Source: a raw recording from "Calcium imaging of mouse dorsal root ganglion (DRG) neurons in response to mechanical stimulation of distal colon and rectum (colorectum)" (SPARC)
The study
The authors image mouse dorsal root ganglia (DRGs) still connected to the colorectum ex vivo, to characterise which sensory neurons respond to mechanical and chemical stimulation of the colorectum and where they lie.

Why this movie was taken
It is one of many recordings across ganglia, imaging layers and stimuli, not chosen for what it shows; it may be uneventful. It shows the L6 DRG of a male mouse, 23 weeks, zymosan group. VGLUT2 sensory neurons express GCaMP6f (brighter when calcium rises). The stimulus, read from the file name, is probably graded colorectal distension (15 to 60 mmHg); onset times are not recorded. Only a small share of a ganglion's neurons serve the colon. Top: widefield fluorescence, reduced in size. Bottom: the same field, aligned, showing each spot's rise over its baseline relative to its surroundings (black none, white 4%), lightly smoothed in space and time. It hides whole-field changes; focus shifts, movement or drifting debris can light it up, and rings or crescents are probably dust on the optics. 175 frames cover about 35 s (timing estimated from this mouse's other recordings); one frame in 12 was kept, so brief events can be missed. Scale not recorded.

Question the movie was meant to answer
Does fluorescence change in any individual neurons during the recording, and if so where and when?

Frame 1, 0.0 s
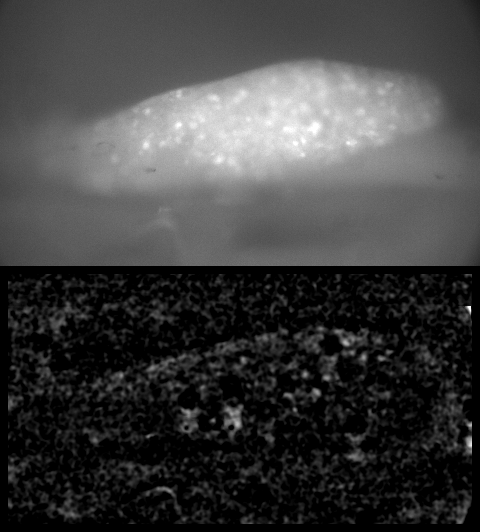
The L6 ganglion holds the cell bodies of sensory neurons whose axons run from pelvic targets, including the colorectum, to the spinal cord. Each is pseudounipolar: one stem axon splits into a peripheral and a central branch, so a spike set off by stretch in the gut wall can invade the soma and open voltage-gated calcium channels. GCaMP6f in the VGLUT2 neurons, a group that includes most nociceptors, reports that calcium entry, typically rising within a fraction of a second and fading over about a second after brief firing. Distension, probably stepped from innocuous to noxious pressures, should therefore pick out the few colonic afferents; zymosan, an inflammatory agent, is used in such work to sensitise them.

At the start, many somata stand out from the hazy glow of deeper, out-of-focus cells. Their steady brightness reflects reporter level, resting calcium and depth, so a bright neuron is not necessarily a firing one. In the relative-change map, two patches in the ganglion and several smaller spots sit weakly above baseline. The two patches are irregular, similarly shaped and each pierced by a dark dot, which suggests a small shift of tissue or optics more than two active somata. The small spots could be neurons with slightly raised calcium, but one frame cannot show a transient. No neuron is clearly responding yet.

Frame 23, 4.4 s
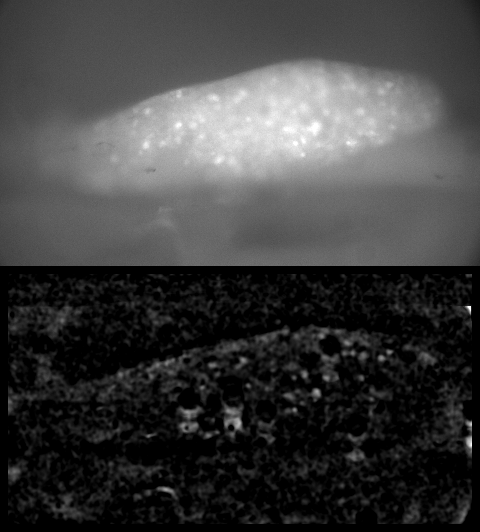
No neuron in the L6 ganglion shows a clear calcium transient over these 4.4 s. The bright somata keep the same pattern and relative brightness, and the small spots toward the upper and right part of the ganglion, weakly above baseline from the start, neither climb nor decay; they only stand out better as the background grain falls. Brief firing would give GCaMP6f a quick rise and a fade over about a second, so a plateau this steady argues against a fresh burst. Sustained firing or slightly higher resting calcium in some of these cells remains possible, as do slow bleaching or focus drift measured against the baseline.

The two pierced patches also hold their shape and strength, which fits a fixed shift of tissue or optics better than fluctuating activity. Probably distension has not begun, or its pressure is still below threshold for the colonic afferents in focus; a brief event between the kept frames could be missed.

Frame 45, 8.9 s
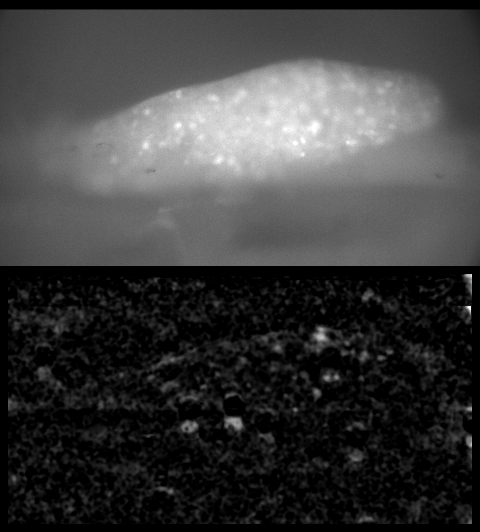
Two sensory neurons on the upper margin of the ganglion have probably fired, soon after the tissue began to be pulled. The stronger is a compact, soma-sized spot that is absent at 6.6 s, clear by 7.0 s, brightest at 7.8 s, and down to about a third of its rise by 8.9 s. That fits calcium entering the soma during a short burst of spikes, then being cleared by pumps and buffers as GCaMP6f releases it. A second, weaker cell, three to four soma-widths farther down the margin from the apex, brightens at 7.4–7.8 s and is back to baseline by 8.7 s. Both rise and fall while the displacement only grows, so movement alone does not explain them.

The ganglion starts to shift at about 6.2 s and creeps further through the interval, as the growing blank strip from realignment shows. Both cells follow within about 1.5 s. The first distension step pulling on the attached gut would fit, since preparations of this kind use 5-second steps of 15 to 60 mmHg (PMC6513768), but onset is unrecorded and spontaneous firing remains possible. A broader, irregular spot closer to the apex appears by 7.0 s and persists; it lies beside a dark disc, so displaced dust or sustained firing in a deeper cell could produce it. The two pierced patches change shape with the shift, strengthening the optical reading.

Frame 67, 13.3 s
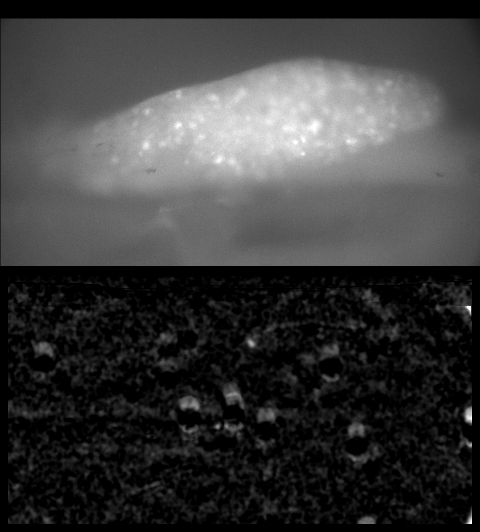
The second neuron on the upper margin, on the slope below the apex, keeps firing in short bursts: its compact spot brightens at 9.7 s, again at 10.9–11.1 s, fades by 12 s, and is rising once more at 13.1–13.3 s. It lies three to four soma-widths from the cell that flashed near 8 s, whose signal reaches baseline by about 9.9 s and does not return, so these are two cells. The first two bursts come while the ganglion is held displaced, with hardly any movement, which favours repeated spiking with calcium clearance between bursts. The third begins about half a second after a new pull, where displacement is a greater worry, but the spot keeps its exact place on the tissue.

The first pull lets go at 11.1–11.3 s, after about 5 s, and a second, larger one begins near 12.7 s. A hold that long, with a sharp release and a quick renewed pull, looks like stepped distension, though pressure is not shown. Soma-sized spots in the right half strengthen from 11.3 to 12.5 s and vanish with the second pull; they were lit at the start too, so they mark the resting position more than synchronous firing. The irregular apex spot outlasts the release by about a second before fading by 13.1 s. Position alone does not account for that lag, so sustained firing in a deeper cell or slow tissue relaxation both remain possible.

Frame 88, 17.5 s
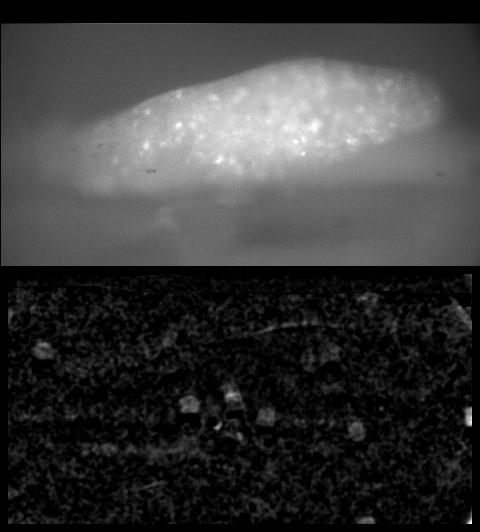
The second margin neuron fires again during the new pull, in two bursts. Its compact spot peaks near 13.7 s as its strongest signal so far, drops by 14.5–14.7 s, brightens once more at 14.9–15.1 s and is gone by about 16 s. The second, smaller rise comes with the tissue almost still, so displacement cannot explain it, and it makes firing the better reading of the first as well. This cell was active in the previous pull and quiet once that pull was released, so a stretch-sensitive afferent is plausible. It falls silent with the tissue still displaced, as an adapting ending would.

The ganglion moves a little further until about 14.7 s, then holds to 17.5 s, displaced about twice as far as in the first pull. The neighbouring margin brightens into a thin line from 13.3 s and stays lit to 17.5 s, tracing the tissue edge. A small spot over the bright somata low in the ganglion also stays lit as long as the tissue is displaced, and a row of weaker ones beside it fades by 17.5 s. Slight displacement of bright cells explains these better, although maintained firing in the first cannot be excluded.

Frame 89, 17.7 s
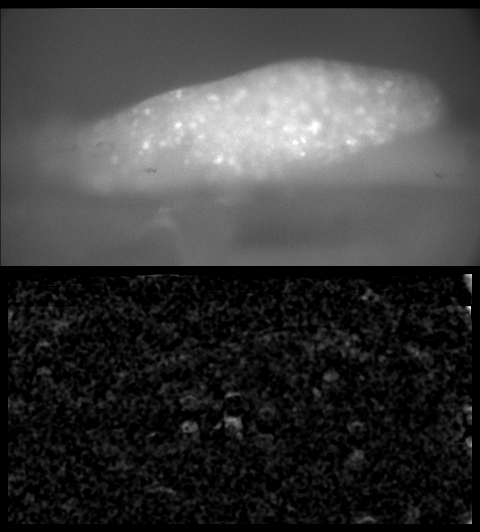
The L6 ganglion springs most of the way back toward its starting position within about 0.2 s, as the shrinking blank strip shows, and no neuron fires convincingly as it moves. The pull on the tissue has probably eased. A fall in colorectal pressure or the end of a gut contraction could do this, but so could a bump to the preparation.

The margin line and the weak row low in the ganglion almost vanish together, while the spot over the bright somata there weakens. Calcium clearance should take longer and be less synchronous across cells, so this strengthens displacement over maintained firing.

The new compact spot below the apex is soma-sized, but it fills the place of a dark disc whose bright partner disappears, so it is probably dust. A smaller spot beside it has no obvious partner and could be a neuron, though its appearance with the jump makes that weak evidence. The two pierced patches return as well, which fits their optical origin.

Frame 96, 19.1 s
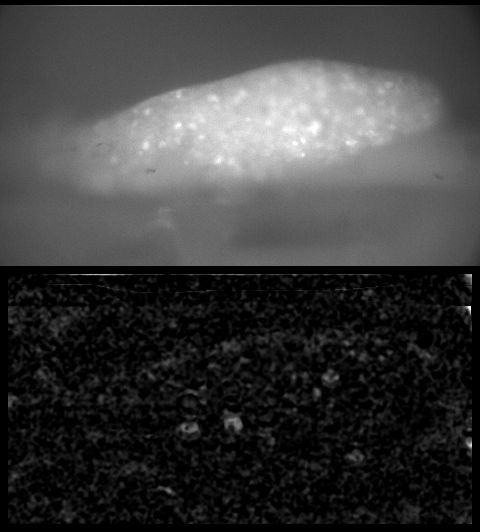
No neuron in the L6 ganglion produces a convincing calcium transient as the tissue finishes settling back. The blank strip shrinks a little more, so the quick recoil near 17.7 s is followed by a slower return, as expected of soft tissue relaxing once a pull eases; whether colorectal pressure fell is not shown.

A broad band along the upper margin lights up from 17.9 s, holds to 18.9 s and fades by 19.1 s. So many neighbouring cells changing together, along the tissue edge, suits a slight tilt or focus change better than synchronous firing. The neuron that probably fired earlier on that margin does not stand out from the band, so no further burst can be claimed.

The spot below the apex gains a dark disc above it by 18.7 s, confirming dust. Its smaller neighbour stays lit throughout, without the decay a brief burst would give; maintained calcium elevation remains possible, but displacement is likelier.

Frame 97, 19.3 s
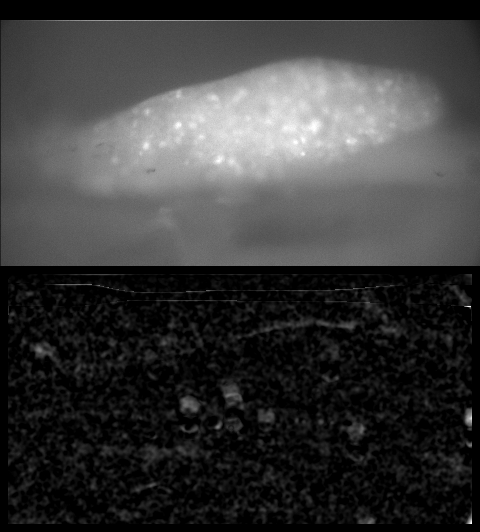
The L6 ganglion is displaced again within about 0.2 s, in the same direction as before, as the blank strip widens abruptly. This is the third pull, and its start near 19.2 s follows the starts near 6.2 and 12.7 s by about 6.4 s each time; the first two were each held for about 5 s. Such even timing fits automated distension steps, which in published preparations of this kind last 5 s each (PMC6513768), much better than handling. Rhythmic gut contractions are less likely but cannot be excluded without a pressure trace.

No sensory neuron fires convincingly with this tug. The thin line along the apex returns, as in the earlier displacement, tracing the tissue edge rather than single somata. Several soma-sized spots appear mid-ganglion, but most lie beside dark discs or crescents and replace the two pierced patches, so they are probably dust. The smaller spot below the apex disappears with its dusty neighbour, weakening maintained calcium elevation there. Many somata also look softer, so slight defocus or motion blur could hide a weak transient.

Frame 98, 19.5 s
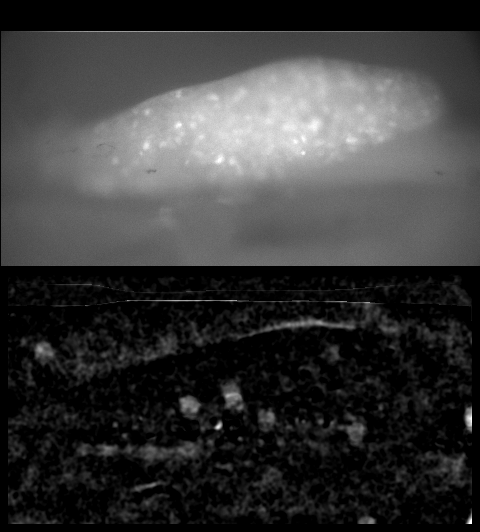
The L6 ganglion is pulled further in the same direction, with the blank strip widening again by a similar step, so the tug that began near 19.3 s lasts more than one kept frame. Soft tissue drawn along by its nerve would move this way if the gut contracted or was distended further, though handling remains possible.

No sensory neuron shows a convincing calcium transient. The upper margin brightens as a long, continuous line, with a haze outside it and a dark zone just inside, and a broad band appears low in the ganglion. Such contours, many cells long, fit edges of the glowing tissue moving or tilting relative to the baseline, not separate somata firing. The strongest compact spot, mid-ganglion, grows from the crescent already beside a dark disc, so dust is likelier than a burst. The larger mid-ganglion patches mostly strengthen in place together, which also suits displacement. A weak colonic response could be hidden beneath these changes.

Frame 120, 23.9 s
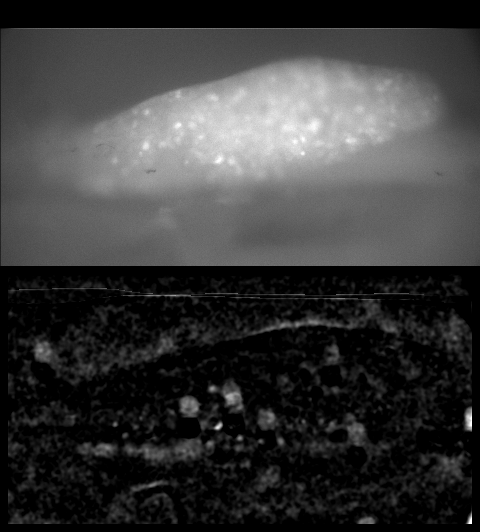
Two sensory neurons probably fire while the L6 ganglion is held in its displaced position. The second margin neuron gives a faint, brief spot just inside the tissue edge at 20.3–20.7 s, about a second after this pull began. It is weak and touches the bright margin line, but it has the place and short duration of that cell's earlier bursts, which would make this its third successive pull with activity. A neuron in the middle of the ganglion, beside the dusty patches, brightens briefly at 21.5–21.9 s, fades, then begins a second rise near 23.3 s that is still growing at 23.9 s. The tissue barely moves at these times and the spot has no dark partner, so calcium entry is the better reading.

The hold itself relaxes only slowly, the blank strip narrowing slightly by 23.9 s, as expected of soft tissue creeping under a steady pull. Most other lit features behave as fixed offsets. The large mid-ganglion patches hold steady, and dark discs become clear just below several of them, confirming displaced dust. A row of small spots over the bright somata low in the ganglion also stays nearly constant, so displacement is likelier than maintained firing there.

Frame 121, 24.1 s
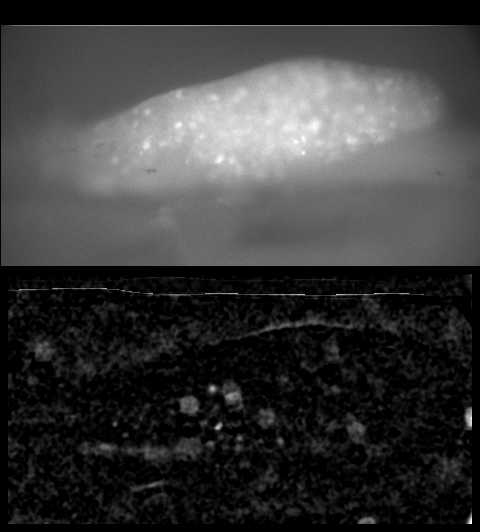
The neuron in the middle of the L6 ganglion is still gaining calcium. Its compact spot brightens further between 23.9 and 24.1 s, extending a rise that began near 23.3 s, while almost everything tied to displacement fades: the dusty patches and their dark partners, the margin line and the band low in the ganglion. A signal caused by the tug should weaken with them, and this spot has no obvious dark partner, so calcium entering one soma during a train of spikes is likely. A rise lasting most of a second suggests several spikes in succession. Firm identification still needs the decay.

The ganglion meanwhile eases further back, as the narrowing blank strip shows, so the pull is probably ending. The rise started before this easing, so falling stretch did not trigger it. The cell could be a colonic afferent firing late in a held stretch, but neither its target nor the pressure is shown, and spontaneous firing is equally possible.

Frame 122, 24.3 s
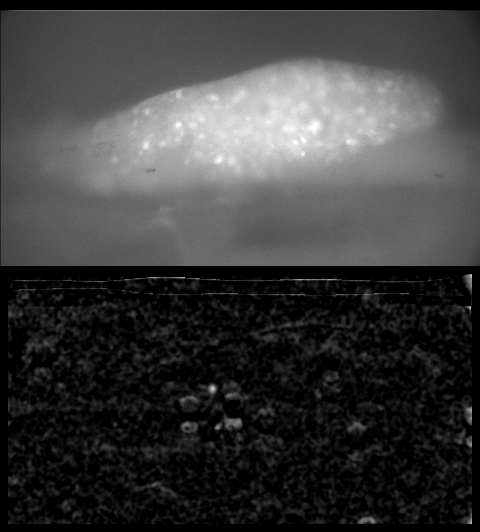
The mid-ganglion neuron probably did fire. Its compact spot keeps its place and even brightens a little while the ganglion springs most of the way back toward its starting position, as the blank strip narrows sharply. Dust fixed in the optics should move relative to the realigned tissue, as the neighbouring patches do by splitting into bright and dark pairs. This spot stays with the tissue, so raised calcium in one soma is the better reading. The rise has now run through the end of the hold into the release, so spiking probably continues; the decay remains untested.

The margin line, the low band and the small spots beneath the patches fade together, too synchronously for separate cells clearing calcium, which supports displacement. A small elongated spot below the candidate also holds its place but dims; dark dust beside it leaves its origin uncertain.

This recoil comes about 5 s after the pull began, as the two earlier ones did, which fits the end of a timed distension step.

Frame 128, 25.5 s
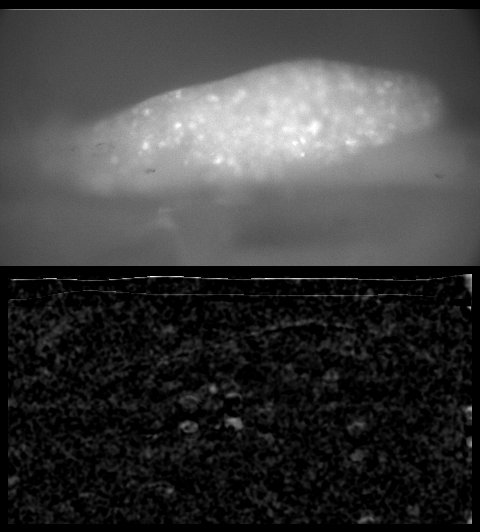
The mid-ganglion neuron now shows the decay its rise lacked, making it a well-supported calcium transient. Its spot is brightest at 24.5–24.7 s, loses about half its intensity by 25.1 s, rises slightly again at 25.3 s and lingers to 25.5 s. The dusty patches beside it barely change between 24.5 and 25.3 s, so the fall is not simply the displacement signal fading. More than a second of climbing and a quick partial fall fit a train of spikes that stops, after which pumps and buffers clear calcium and GCaMP6f dims; the small late rise suggests a few more spikes.

The ganglion finishes its recoil by 24.5 s, rests, then starts to shift slightly again at 25.5 s. The transient began during the hold, before the release, and peaked after it, so it follows neither the pull nor its end closely. With the same cell's brief rise near 21.7 s, that looks more like irregular or spontaneous firing than a timed response to distension. No other neuron fires convincingly.

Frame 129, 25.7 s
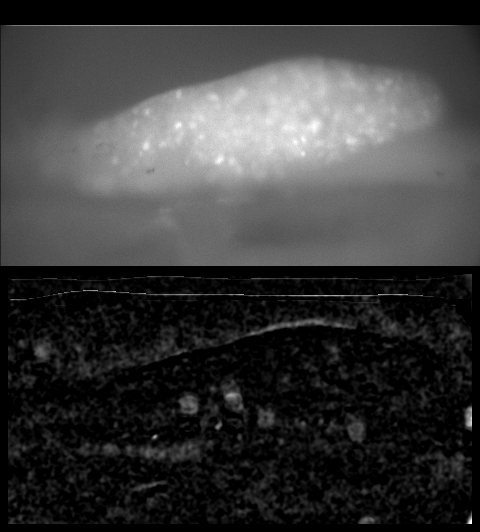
The L6 ganglion is pulled for the fourth time within about 0.2 s, in the same direction as before, as the blank strip widens abruptly. The pulls begin near 6.2, 12.7, 19.2 and 25.6 s, about 6.4 s apart, and the first three were each held for about 5 s. Their size grew too, with displacements in a ratio of roughly 1:2:3. Equal holds and rising amplitude fit graded distension, which in published preparations of this kind runs through 15, 30, 45 and 60 mmHg in 5-second steps (PMC6513768), better than accidental bumps or free gut contractions. Pressure itself is not recorded.

No sensory neuron shows a convincing new transient. The margin line and low band return together, as in earlier pulls. A small spot brightens below the mid-ganglion candidate, in the same place as a faint one at 25.5 s and over a cluster of bright somata; its brightness follows displacement in every pull, so movement of those cells explains it better than firing. A smaller spot to its lower left lies beside a dark speck, so it is probably dust.

The candidate neuron's weak remainder fades further, as completed calcium clearance would make it, though the coincidence with the pull makes this weaker evidence than the earlier decay.

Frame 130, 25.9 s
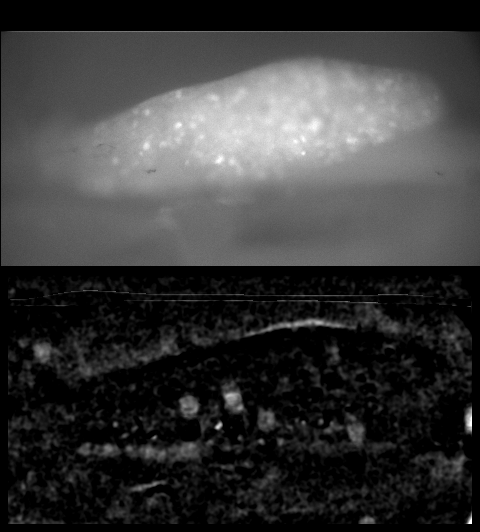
The L6 ganglion is still being pulled in the same direction: the blank strip widens again by a smaller step and now matches the extent of the previous pull. The bright somata and dust specks, smeared at 25.7 s, are crisper, so the tissue was probably moving fastest then and is slowing. If this is the last and highest distension step, the attached nerve is drawn no further than by the one before, as tissue near the limit of its slack would behave.

No sensory neuron shows a convincing new transient. The small spot below the mid-ganglion candidate brightens a little, and weaker specks appear in a scattered row across the lower ganglion. Several lie on or just beside bright somata, so slight misalignment and regained sharpness explain them better than several neurons firing together. The mid-ganglion patches now have dark discs below them, again marking dust.

The candidate neuron no longer stands out, consistent with cleared calcium, though this strong displacement could mask a weak remainder.

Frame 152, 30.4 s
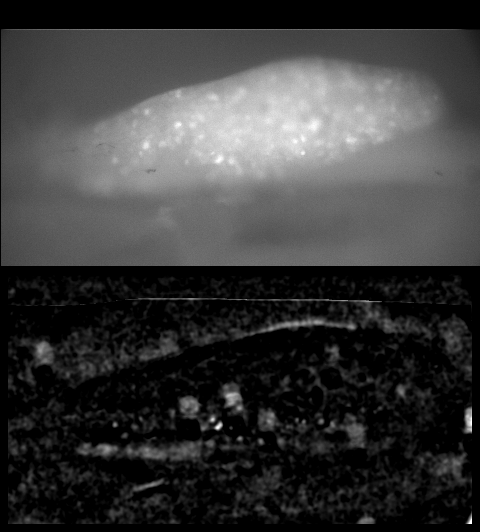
The second margin neuron probably fires again, about a second after the fourth pull began. Its compact spot appears just inside the tissue edge at 26.6 s, peaks at 27.0 s and is gone by 28 s, with the ganglion held almost still. It sits exactly where that cell's earlier bursts did, so this one neuron has now signalled during all four pulls and never during the rests between them. That pattern fits a low-threshold colorectal afferent, a class that in this preparation responds at every pressure step (PMC6513768). Pressure is unrecorded, so the link rests on tissue movement.

A neuron in the right part of the ganglion has probably begun to fire as well. Its soma-sized spot is faint at 28.2 s, clear at 28.8–29.0 s, weaker at 29.6 s and stronger again at 30.4 s. The tissue barely moves over that time and the spot has no dark partner, so displacement or dust explains it less well. Partial decay and recovery would fit two bursts, with calcium only partly cleared between them. It was much weaker in the earlier pulls, so late recruitment by stronger stretch is possible.

The margin line, low band and row over the bright somata stay nearly constant, as a fixed offset would. A tiny spot beside the brightest of these grows slowly from 26 s to 30.4 s, a drift more than a transient.

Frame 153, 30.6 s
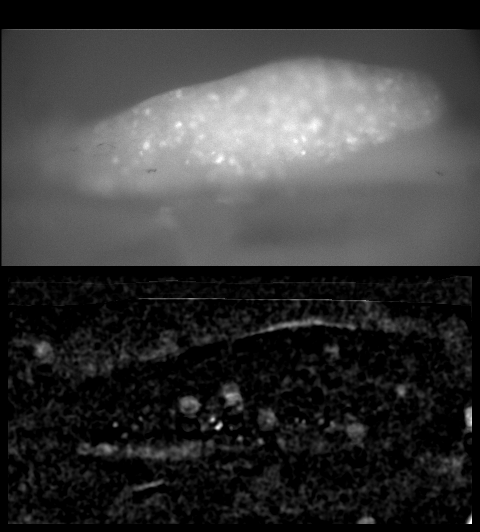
The probable firing neuron in the right part of the L6 ganglion keeps its calcium signal over this 0.2 s. Its compact spot holds its place and brightness, while the dark dust discs beneath the mid-ganglion patches grow shallower together. That independence modestly supports raised calcium in one soma, but GCaMP6f would still be bright this soon after a short burst, so the decay that would secure it is still missing.

No other neuron joins in. The small spots over the bright somata low in the ganglion stay almost constant, and the margin line dims only slightly, as displacement signals would.

The ganglion itself has barely moved, since the blank strip is nearly unchanged. A second faint line nearer the frame's top, with the shallower discs, hints that the pull is about to ease: the map's smoothing over time may already blend in a recoil, which would otherwise be unseen here.

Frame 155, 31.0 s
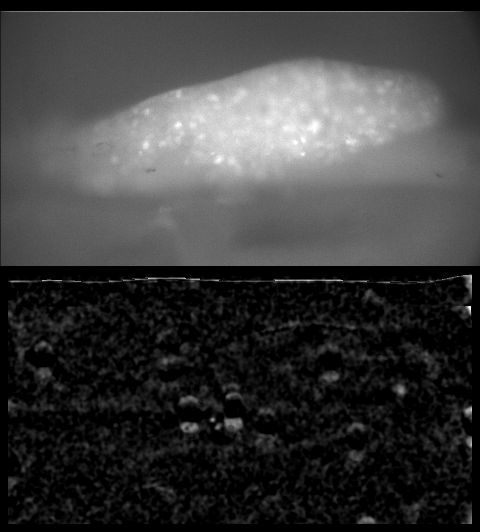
The probable firing neuron in the right part of the L6 ganglion keeps its calcium signal through a fast recoil of the tissue, which makes firing more credible than at 30.6 s. Its compact spot stays in place on the realigned tissue at nearly constant brightness, while dust splits into bright-dark pairs and the margin line, low band and row over the bright somata fade together. The signal has now been up, unevenly, for about 2 s, longer than one brief burst usually leaves GCaMP6f bright, so repeated or continued spiking is likely; a decay is still missing. The small pair of spots between the dusty patches dims without vanishing, so displacement probably explains much of it.

Most of the return happens by 30.8 s, then slows. Releases near 11.2, 17.6, 24.2 and 30.7 s each follow a hold of about 5 s, so the four pulls match four timed distension steps with deflation between them. This neuron brightened about 3 s into the last hold, which a slowly recruited afferent could do, but one late response leaves any link to stretch a guess.

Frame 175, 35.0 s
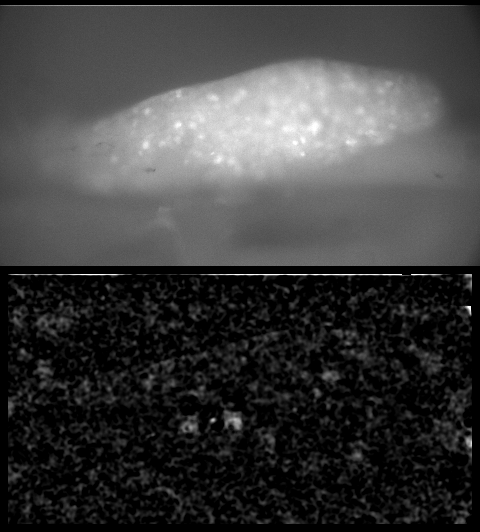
The neuron in the right part of the L6 ganglion probably ended its burst soon after the pull was released. Its compact spot, clear at 31.0 s, has lost most of its intensity by 31.6 s, flickers faintly near 32.2 s and is gone by about 32.6 s, while the dusty patches persist and the tissue moves only slightly. That fits calcium clearance after spiking stops and supplies the missing decay, though residual settling weakens this.

The ganglion creeps back until about 33 s, then stays still. No fifth pull arrives near 32 s, when the 6.4 s spacing would have brought one. A programme of four distension steps would end exactly so, whereas rhythmic contractions would more likely have continued. The second margin neuron, active in all four pulls, also stays silent now.

A small cell between the dusty patches may then have fired. Its spot nearly vanishes at 32.4 s, climbs from 33.0 to 34.4 s and dims slightly by 35.0 s, while its dusty neighbours barely change. Rising calcium is possible, but the spot is tiny, had been brightening slowly through the last hold, and lies beside bright somata, so slow drift or slight misalignment explains it about as well. Without a pressure trace or tracer, no cell can be firmly called colonic.

